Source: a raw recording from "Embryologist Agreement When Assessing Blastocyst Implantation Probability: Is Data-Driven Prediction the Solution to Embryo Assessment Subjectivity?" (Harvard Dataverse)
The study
Embryologists and a data-driven model graded videos of human IVF embryos for implantation probability, to examine how well such assessments agree. There are no treatment or control groups. The grade and outcome of this embryo are not given.

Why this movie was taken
It is one recording of many, collected as material for grading and not chosen to show a particular event; it may be uneventful. One living human embryo sits in a round culture microwell of a time-lapse incubator (EmbryoScope-type, inferred). Grey is label-free transmitted light at one focal plane; there is no fluorescent marker. The large ring is the well wall. 471 frames, about 15.0 min apart (slightly uneven), run from 0.3 h to 117.9 h on the instrument's clock; frame 100 = 25.1 h, 200 = 50.1 h, 300 = 75.1 h, 400 = 100.2 h. Clock zero is inferred to be insemination. Insemination method, culture conditions and pixel size are unknown; no stimulus is recorded. The file comes from a compressed MP4, shrunk from 500 to 360 px, with corner labels blanked, fixed contrast and no registration. Abrupt whole-field changes of position, focus or brightness are probably from the instrument or dish handling. A single plane hides out-of-focus structures.

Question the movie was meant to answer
How does this embryo's appearance change over the recording, when do visible changes occur, and what features could an observer use to assess it?

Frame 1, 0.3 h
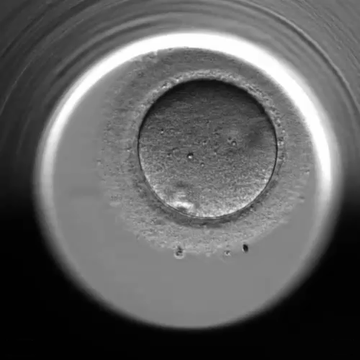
The system is a human egg at the start of development, a single cell enclosed in its zona pellucida, the glycoprotein coat that will hold the dividing cells together. Sperm entry normally triggers calcium oscillations, cortical granule release and completion of meiosis II with extrusion of a second polar body. Two pronuclei then form, meet and break down before the first cleavage, roughly a day after insemination. Early divisions run on maternal RNA and proteins. The embryonic genome takes over mainly around the four- to eight-cell stage, before compaction and blastocyst formation. The recording tests how far this embryo gets, and how promptly and evenly, which is what embryologists grade.

Here the egg is one undivided, round cell with an intact, smooth membrane, nearly filling its zona, so little perivitelline space is visible. Its cytoplasm is finely granular with a few small refractile inclusions. No pronuclei are visible, as expected this early, so fertilization cannot yet be judged. A bright patch with a dark spot at one edge could be a polar body above or below focus, or a cortical irregularity. The broad granular halo outside the zona is probably leftover cumulus-corona material. Its sparseness suggests the egg was stripped, as is done for ICSI, but that is a guess.

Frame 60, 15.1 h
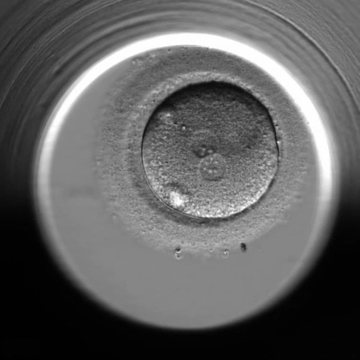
The egg has been fertilized and is now a zygote. Two pronuclei, presumably one from the egg and one from the sperm, formed between 7.8 and 10.1 h. One is a clear round vesicle with several small nucleolar precursor bodies. The other, just above it, has a fainter outline and clustered dark-and-bright bodies, so its size is hard to judge in this plane. By 15.1 h the clearer pronucleus has moved inward to touch its partner near the cell centre. In human zygotes, microtubules from the sperm centrosome and dynein drive this movement, while DNA replicates in each pronucleus.

A small bright patch at the upper-left cortex, present by 2.8 h, could be the second polar body, but extrusion was not resolved. The older patch has stayed put. The cell narrowed by about 6% by 2.8 h and then slowly regained most of its width, perhaps through cortical contraction and relaxation after activation, although focus may contribute. Both pronuclear membranes persist, so mitosis has not begun.

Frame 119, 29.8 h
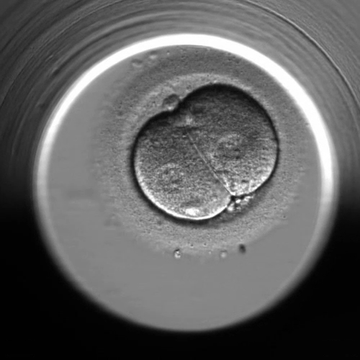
The zygote has completed its first mitosis and is now a two-cell embryo in interphase. By 17.6 h both pronuclei were clearly outlined, similar in size and pressed together. Their nucleolar precursors gathered toward the shared border, most tightly at 21.6 h, as microtubules and attached chromatin are known to cause. Both pronuclear envelopes were still present then and gone by 21.8 h, presumably through CDK1-driven breakdown, freeing the chromosomes for the spindle. A furrow showed at 24.1 h and two cells at 24.3 h, slightly early but within the usual range if clock zero is insemination (the median in euploid embryos is 25.8 h, PMC11540439).

The daughters were first rounded and overlapping, and a burst of blebs or fragments formed near the cleavage plane from about 24.6 to 25.6 h. They have since flattened together along a straight border, probably as cortical tension fell and adhesion grew. Fewer fragments are now visible, at one end of the border; the rest may have been reabsorbed or lie out of focus. The blastomeres look similar in size, each with one visible nucleus, features graders favour. A round body at the opposite notch, first seen as the furrow formed near the smaller cortical patch, is probably a polar body, though a fragment is possible.

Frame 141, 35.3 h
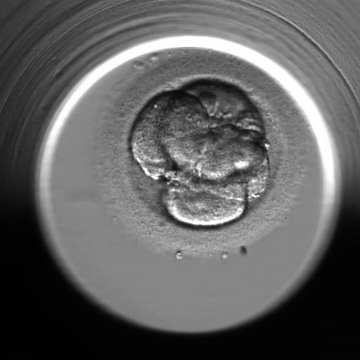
Both blastomeres have gone into their second mitosis, turning the two-cell embryo into a crowded cluster of probably four cells, with some cytokinesis still finishing. The two cells are slightly out of step. One nucleus was faint by 32.6 h and could not be made out soon after, while the other stayed distinct, its nucleolar precursors visible, until 33.3 h and was gone by 33.6 h, consistent with staggered nuclear envelope breakdown. Both cells then rounded and peeled apart, opening a gap along their border by 34.3 h. Mitotic cells generally raise actomyosin tension while adhesion loosens, which would explain this.

The cell that lost its nucleus first also divided first. By 35.1 h a new border and an outer notch split it, while its sister was still whole. By 35.3 h the sister had become long and lobed over its neighbours, so it is probably cleaving too, about 11 h after the first division. That near-synchrony and interval are favourable signs. Less favourable are the uneven outlines and small fragments between cells, though mitotic blebbing may be transient. Overlap prevents a firm count, so an abnormal split into more than four cells cannot be excluded. Before cleavage, the round body at the notch stayed separate beside the blastomeres, supporting a polar body.

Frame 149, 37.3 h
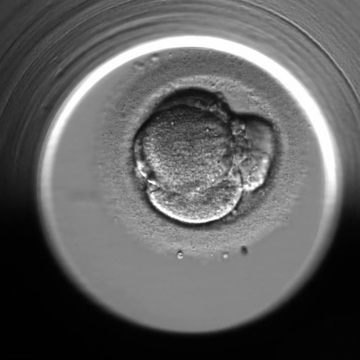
The embryo has settled from division into what is probably a four-cell stage. One large front blastomere overlaps a lower cell, a side cell and a deeper cell seen as a dark crescent behind it. At 35.6–36.1 h the front mass was still long and indented, spanning onto the side cell. By 36.3 h it had become a round cell with a clear border there, which fits a late furrow closing, although a cell sliding or retracting over its neighbour would look similar.

From 36.6 h the front and lower cells spread and pressed together with smoother outlines, probably as cortical tension fell after mitosis and cell contacts grew. The overlapping arrangement suggests a tetrahedral packing, which gives each cell more neighbours, but one plane cannot confirm it.

Small fragments persist between the front and side cells and at the opposite edge, so the blebbing was not wholly transient. Graders would count this against the embryo. No nucleus is clearly visible, so re-formation and nuclear number cannot be judged.

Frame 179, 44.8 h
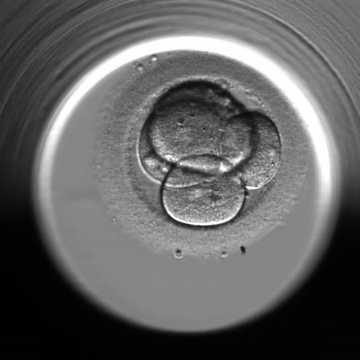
The embryo is holding at the four-cell stage, with the blastomeres in interphase and rearranging rather than dividing. No new furrow appears about 9.5 h after the second cleavages began, which is expected because human four-cell stages commonly last around half a day. In other human embryos, the cells now replicate DNA and begin the shift toward embryonic transcription, neither of which is visible here.

Most movement came early. By 39.8 h the side cell had rounded and the front cell overlapped it, while the deeper cell's outline emerged on the far side. Relaxing cortices and growing contacts probably drove this. Later changes were slower until the lower cell's upper edge appeared across the front cell, from about 43.3 h, through sliding or a focus change.

The four outlines and their overlap strengthen the tetrahedral reading. Fragments have largely cleared between the front and side cells, through resorption or displacement, but some remain at the margins. A single faint round nucleus showed in the front cell from about 38.8 to 41 h, which fits re-formation after mitosis, and a brighter zone in the lower cell may be another. Nuclei in the side and deeper cells are hidden, so abnormal nuclear number there cannot be excluded.

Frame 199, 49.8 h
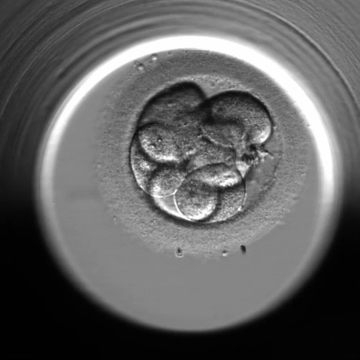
The embryo has left the four-cell stage and is in its third round of cleavage, with cells dividing one after another. The front blastomere went first, about 10 h after the second cleavages began. Still one broad cell at 44.8 h, it was deeply notched from both sides by 45.1 h, with small fragments along the new boundary between two rounded parts. By 46.6 h the larger part had narrowed to a small round cell beside another granular outline. This could be the daughters settling, a hidden neighbour coming into view or a further division. The lower cell, whole at 45.8 h, had become two overlapping round outlines by 46.1 h, consistent with daughters stacked in depth. A small body became clear beside it by 49.1 h, either a small blastomere or a large fragment.

The side cell held its shape until 49.6 h. By 49.8 h its region had reorganised abruptly, leaving a fluid-filled gap and ruffled, dark membrane or fragments at a deep notch, probably a cleavage in progress. The deeper cell's division is unresolved.

Roughly six to eight cells are likely, but overlap prevents a firm count. Some stagger is common at this stage, as cell cycles diverge; apparent size inequality and renewed fragmentation would lower a grade if they persist.

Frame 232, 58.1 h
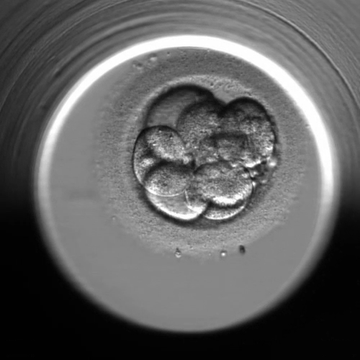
The embryo finishes the busy part of its third cleavage round early in this interval, then settles into roughly an eight-cell stage. The change is fastest before about 52.6 h. The side cell's region spreads into the gap beside the notch, the ruffled membrane there gives way to small rounded bodies, and new curved borders divide the area into several overlapping outlines. This fits completed cytokinesis with some cytoplasm shed as fragments, though the furrow itself is not resolved.

From 53.8 h no clear division is seen. The cells are probably in interphase, and they press together and slide: the oval cell nearest the notch broadens over its lower neighbour. The body noted earlier at 49.1 h as a possible fragment looks more like a small blastomere, having widened and kept a smooth outline.

Outlines stay distinct, so compaction has not begun. Fragments persist at the notch and cell sizes look uneven, both unfavourable for grading, but the pace is good. Eight to ten outlines are visible, and overlap prevents an exact count.

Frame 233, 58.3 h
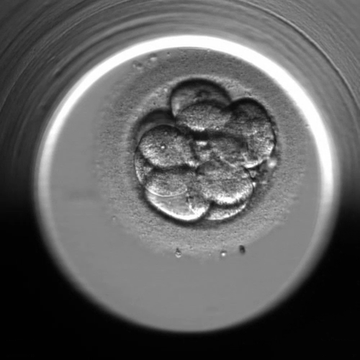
A large deeper blastomere has probably just cleaved, ending the lull. At 58.1 h it formed one broad, smooth dome along the embryo's edge. By 58.3 h, two separate domes with a deep notch between them have replaced it, one bulging farther toward the zona. An actomyosin ring can close a furrow this quickly, but the furrow itself is not caught. The lower cells hardly move, so a whole-embryo focus shift is unlikely, though sliding of overlapping cells remains possible.

The neighbours reorganise too: the oval cell beside the notch becomes shorter and more sharply outlined, a small fluid-filled gap opens beneath it, and the adjoining front cell broadens. They are probably being pushed and pulled by the division, although cortical rounding of their own could contribute.

This tempers my earlier view that the third round had finished: the deeper cell may be its laggard, or the fourth round may be starting. The previous cell's large size favours a laggard. Outlines remain distinct and uncompacted.

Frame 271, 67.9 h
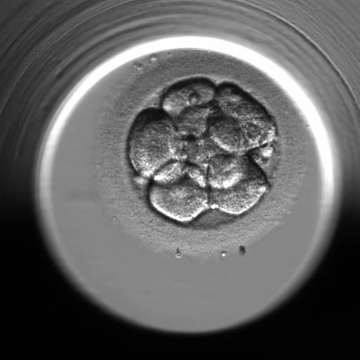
The embryo mostly holds near the eight-cell stage while its blastomeres spread and repack, so the burst of cleavage has given way to a long interphase-like pause. The deep notch persists, which supports separate cells there but does not prove a recent division.

Between 59.9 and 63.1 h, the oval cell beside the notch broadens until it hides the dome behind it. Sliding and spreading explain this better than fusion, although a focus change may help. From 63.1 h, the front cells shift inward, and by 67.9 h two lower blastomeres meet along a straight border. Growing E-cadherin adhesion and relaxed cortices probably drive this. A division among the overlapping central cells around 66–68 h cannot be excluded.

The embryonic genome is normally active by this stage, supplying proteins for compaction. The still-scalloped outline and clear borders show that compaction is not established, and fragments remain at the margins.

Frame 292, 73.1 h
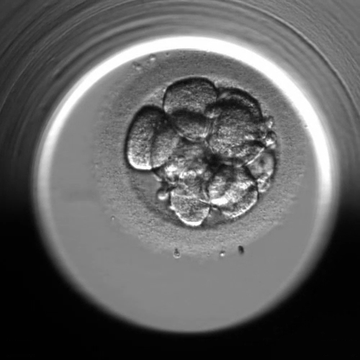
The embryo ends its long pause and enters what is probably its fourth cleavage round, about a day after the third began. Until 70.1 h the cells mainly slide and reshape. In the blastomere at the top, a small round body stays sharp until 70.6 h and is gone by 71.4 h, as an inner lobe emerges. By 72.1 h a border separates the lobe, consistent with cytokinesis. The body may have been a nucleus losing its envelope, but its small size also suits a vacuole.

The neighbour flanking it, still single at 70.4 h, shows two overlapping outlines by 71.6 h, from division or from a hidden cell sliding into view. The two lower blastomeres then change within half an hour of each other. At 72.6 h the outer membrane of one ruffles, and by 72.9 h smaller outlines replace it, one of them new at the embryo's margin. At 73.1 h the other pulls in abruptly, leaving a fluid-filled gap and small blebs. Both are probably divisions.

Mitotic rounding would explain the loosened contacts, so the tightening seen at 67.9 h was not lasting compaction. This later burst favours the 58.3 h event as a third-round laggard. Probably more than ten cells are present, a reasonable pace, but renewed fragmentation is unfavourable.

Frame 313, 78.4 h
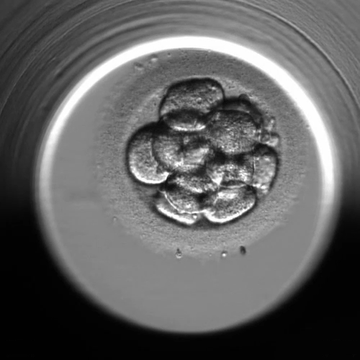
The embryo carries its fourth cleavage round forward, then its cells begin to settle and spread without yet compacting. The fastest change is in the lower-left region: its blastomere is ragged and ruffled at 73.9 h, has a clear rounded outline by 74.9 h, and shows a border between two stacked outlines by 75.9 h. This supports the division suspected at 73.1 h, with cortical blebbing calming as mitosis ends. The cells there then widen into the fluid-filled gap, probably as cortical tension falls and contacts grow.

Centrally, a distinct lobe emerges beside the left pair at 73.9–74.9 h and then presses against it, so another daughter is plausible, though it could have slid into focus. The upper-right front cell looks smaller by 78.4 h, with a crescent-shaped neighbour behind it; division and repacking both fit.

Roughly 12–16 cells are likely, but overlap prevents a count. Individual outlines remain sharp, so strong compaction adhesion is not established. The lower-left bleb is no longer visible, while right-margin fragments persist.

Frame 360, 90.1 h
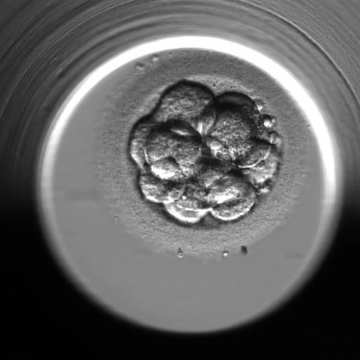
The embryo adds at least one more cell and then begins to draw its cells together, perhaps the first step of compaction. The clearest event is the cleavage of the long left blastomere. It is still whole at 80.9 h. By 81.1 h a ruffled notch with small blebs cuts into it, and by 81.6 h upper and lower rounded cells lie on either side. The abruptness and blebbing fit late fourth-round cytokinesis better than sliding. Central outlines also shift between 80 and 82 h, where neighbouring cells press together and slide, so a division there is possible but not resolved.

Change then slows. By about 86–88 h one broad outline covers the small left-central cells, more likely through spreading or sliding over them than fusion. By 90.1 h the left and top cells are flatter and the notch between them shallower. In human embryos, rising cortical actomyosin tension drives compaction while E-cadherin holds contacts together, so this is probably an early, local start.

Clear borders and remaining notches show that no compact morula has formed. That is late: in euploid embryos compaction first shows at a median of about 80 h (PMC11540439). Rounded fragments remain outside the cells along the right margin, possibly excluded from any morula. Roughly 16 or more cells are plausible, but uncountable.

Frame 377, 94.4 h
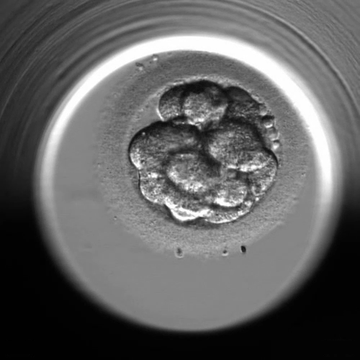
The embryo interrupts its apparent first step toward compaction with another round of division. Until 92.9 h the top blastomere narrows and bulges toward the zona, deepening the notch beside its left neighbour. At 93.4 h its outline is uneven, and by 93.6 h two overlapping outlines replace it, so it has probably cleaved. That is about 21 h after its suspected division near 72 h, which favours the start of the fifth round.

The broad left-central outline follows. It becomes strongly round by 93.6 h, lengthens at 94.1 h and gives way by 94.4 h to an upper-left cell and a central oval one. Mitotic rounding and cytokinesis would fit, but this is less certain: a small three-sided gap seen inside the round outline, where cells meet, shows that several cells overlap there, so sliding between layers could contribute.

The flattening I read at 90.1 h as early compaction was therefore not lasting. Mitotic cortical tension and loosened contacts probably reversed it locally, while the lower cells' outer margin became smoother, perhaps through continuing adhesion. Cell borders remain distinct, an unfavourably late state, and fragments persist at the right margin.

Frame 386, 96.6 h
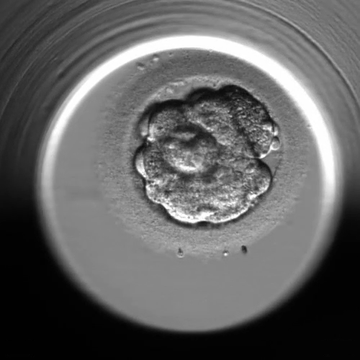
The embryo now begins genuine, broad compaction, within about two hours of its last suspected divisions. At 94.9 h the blastomeres are still separately outlined. From 95.4 h the borders between the right-central and lower cells fade, and by 96.6 h most of that region reads as one continuous granular mass. The top cells flatten against it, the deep upper-left notch fills, and the mass draws in slightly, widening the perivitelline space above it. Compaction in human embryos relies on cortical actomyosin tension, with E-cadherin anchoring the contacts; the cells adhere closely rather than fuse. A focus change could soften some borders, but not easily reshape the outer margin this way.

Compaction is incomplete. One left-central cell stays round under a dark crescent, perhaps still rounded after division or lying in front. The upper-right region keeps a long, sharp border, and a cleft opens below it, so its cells may join late or be excluded. Fragments remain beside it. The pace is late, but the embryo has not stalled.

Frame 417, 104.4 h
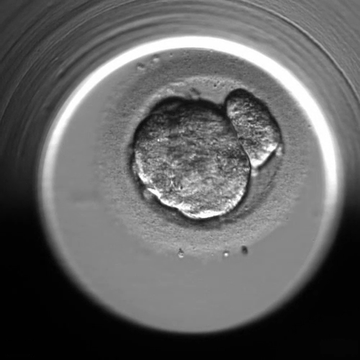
The embryo completes compaction in two steps, forming a nearly smooth morula that leaves out a large cell or cell group at the upper right. By 97.9 h the round left-central cell has merged visually into the mass. By 99.1 h the mass partly reopens: a rounded cell with small blebs pulls out at the right, and by 100.4 h several rounded lobes stand out there and at the upper left. Mitotic rounding in a fifth-round division probably loosened these contacts, although temporary adhesion failure is possible.

Recovery is quick. The right-hand cells are largely drawn back in by 101.9 h and the last left lobe by 104.4 h, presumably through cortical actomyosin tension and E-cadherin adhesion. The mass tightens and perivitelline space opens at the lower right.

The excluded oval body stays sharply bordered, with no visible division, so the exclusion suspected at 96.6 h is now clear. In other embryos, excluded cells are often chromosomally abnormal, which cannot be tested here. Their loss leaves fewer cells for the blastocyst, a grading disadvantage. No cavity is visible yet.

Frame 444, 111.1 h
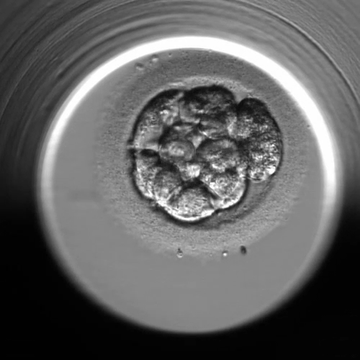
The embryo now loosens its smooth morula back into distinct cells and expands, probably the start of cavitation rather than a simple failure of compaction. Borders return first at the left by 106.6 h, spread through the mass by 107.9 h, and sharpen by 109.9 h, when rounded inner cells are separated by small bright gaps. Thin domes rise at the top and give way to a broader bulge by 111.1 h, narrowing the perivitelline space. The upper-left outer layer now arches around a clear patch, possibly early fluid. In blastocyst formation, Na⁺/K⁺-ATPase in outer cells draws water inward while tight junctions retain it, opening microlumens that merge. Division or decompaction could also restore borders, and no single cavity is established.

The excluded body presses more broadly against the mass, their border blurring from 107.9 h. Its new indentation could reflect two cells, so the exclusion I called clear may be partly reversible; overlap could look similar.

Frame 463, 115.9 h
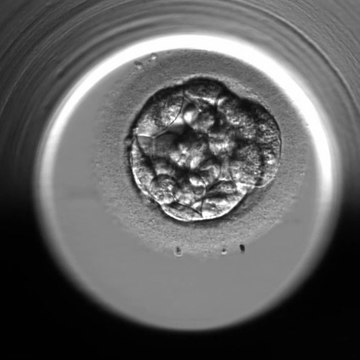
The embryo falters and then swells again, which strengthens the case for early cavitation. The clear patch beneath the upper-left outer layer is largely filled by a sharply outlined round body at 112.6 h, either a cell or a fluid-filled vesicle. By 113.4 h the mass is slightly drawn in and its gaps are obscured, while a small lobe bulges at the lower margin. A brief fluid leak or mitotic rounding could explain this, though focus may hide gaps.

Clear space returns at the left by 114.4 h. Expansion is fastest after 115.1 h: by 115.9 h the top has pushed toward the zona, the lower lobe has merged into a smoother margin, and thin, taut borders frame clear pockets beneath flattening outer cells. Trophectoderm-like cells are probably pumping and sealing in fluid, but no single blastocoel or inner cell mass is evident.

The mass spreads against the excluded body, nearly filling their upper notch. An arc-shaped border persists, so incorporation and overlap both remain possible.

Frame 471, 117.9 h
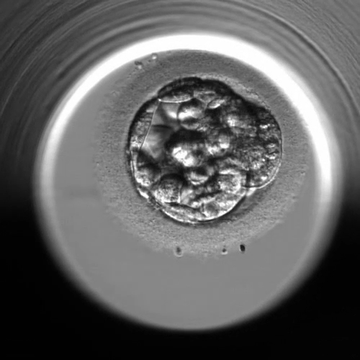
The embryo now forms a more convincing fluid cavity, ending the recording as a probable early blastocyst. The decisive change is between 116.1 and 116.6 h: the thick upper-left outer cell, which bulged inward, is replaced by a flattened cell along the left wall and a lens-shaped one above, meeting at a notch. Division fits, as does rapid stretching or sliding of neighbours. The clear pocket reaches that corner, and by 117.1 h thin, straight borders frame it, as expected if trophectoderm-like cells seal in fluid under tension. A smooth grey body inside it, a cell or vesicle, becomes less distinct by 117.9 h.

The embryo's overall size hardly changes, so this is mainly internal remodelling. The cavity is small, and no inner cell mass can be identified among the crowded rounded cells. The arc separating the excluded body fades after 117.1 h, but its lower notch persists, so incorporation remains unproven. Graders would weigh late, limited cavitation and this irregular region against clear developmental progress.

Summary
A fertilized human egg divides without growing inside its zona. It uses maternal stores first and its own genome later, then binds its cells together and pumps fluid between them. Here, two pronuclei formed between 7.8 and 10.1 h, met by 15.1 h and were gone by 21.8 h. Two cells were present by 24.3 h and probably four from about 35–37 h. Staggered third-round divisions from 45 to 53 h gave roughly eight cells, with a possible laggard at 58.3 h. After a long pause, divisions resumed from about 71 h, with one late cleavage caught at 81.1 h.

A brief flattening near 90 h was reversed by apparent divisions at 93–94 h. Compaction began at 95–97 h, partly reopened at 99–100 h and was nearly complete by 104.4 h, leaving out an upper-right region. Borders returned from 106 h. Clear pockets then appeared, faltered near 113 h and regrew, ending at 117.9 h as a probable early blastocyst with a small cavity. Cortical tension, adhesion and ion pumping probably drove these later changes, but none was measured.

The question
The movie answers the question partly. Its appearance changed from zygote to overlapping blastomeres (44.8 h), distinct uncompacted cells (67.9 h), a compacting mass (96.6 h) and a probable early blastocyst (117.9 h). Pronuclear timing, first cleavage and broad compaction are clear; later divisions and cell counts are not.

An observer could use the two pronuclei, similar two-cell blastomeres and prompt early cleavages as favourable features. Fragments, unequal cells, late compaction, the excluded region and limited cavitation are unfavourable. If clock zero is insemination, the delay arose late: pronuclear loss and the first cleavages fell within the range for euploid embryos, but lasting compaction began after that range, in which the first sign has a median of 80 h and a 97th percentile of 89 h (PMC11540439). Inner cell mass and trophectoderm cannot be graded reliably in one plane. Without a grade or outcome, the movie cannot show which features predicted implantation.

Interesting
First, the upper-right region stayed outside the morula, then pressed against the expanding embryo, its border fading after 117.1 h. It could be abnormal cells excluded or late rejoining. In other embryos, many excluded cells had lost part of their genome (PMC5575028). Exclusion is fairly certain; reincorporation is not. Focal stacks, membrane and junction staining, and separate chromosome analysis of this region would test both.

Second, compaction loosened more than once, near suspected divisions at 93–94 h and again at 99–100 h. Mitotic rounding may compete with adhesion. Such loosening is common: in one series about 60% of morulas decompacted and recompacted, and fewer than a third of these did so with further cell division (PMC9883889). The loosening is clear here, but its link to mitosis is only moderately supported. Live chromatin and membrane imaging in research-donated embryos could time mitosis against contact loss; tension measurements could test the mechanism.

Third, pockets cleared, filled or became hidden, then returned between 111 and 116 h. Immature junctions may leak, or cells may divide or move through the plane. I have low confidence in leakage. Three-dimensional volume tracking, with a fluid tracer and junction markers, would separate these.

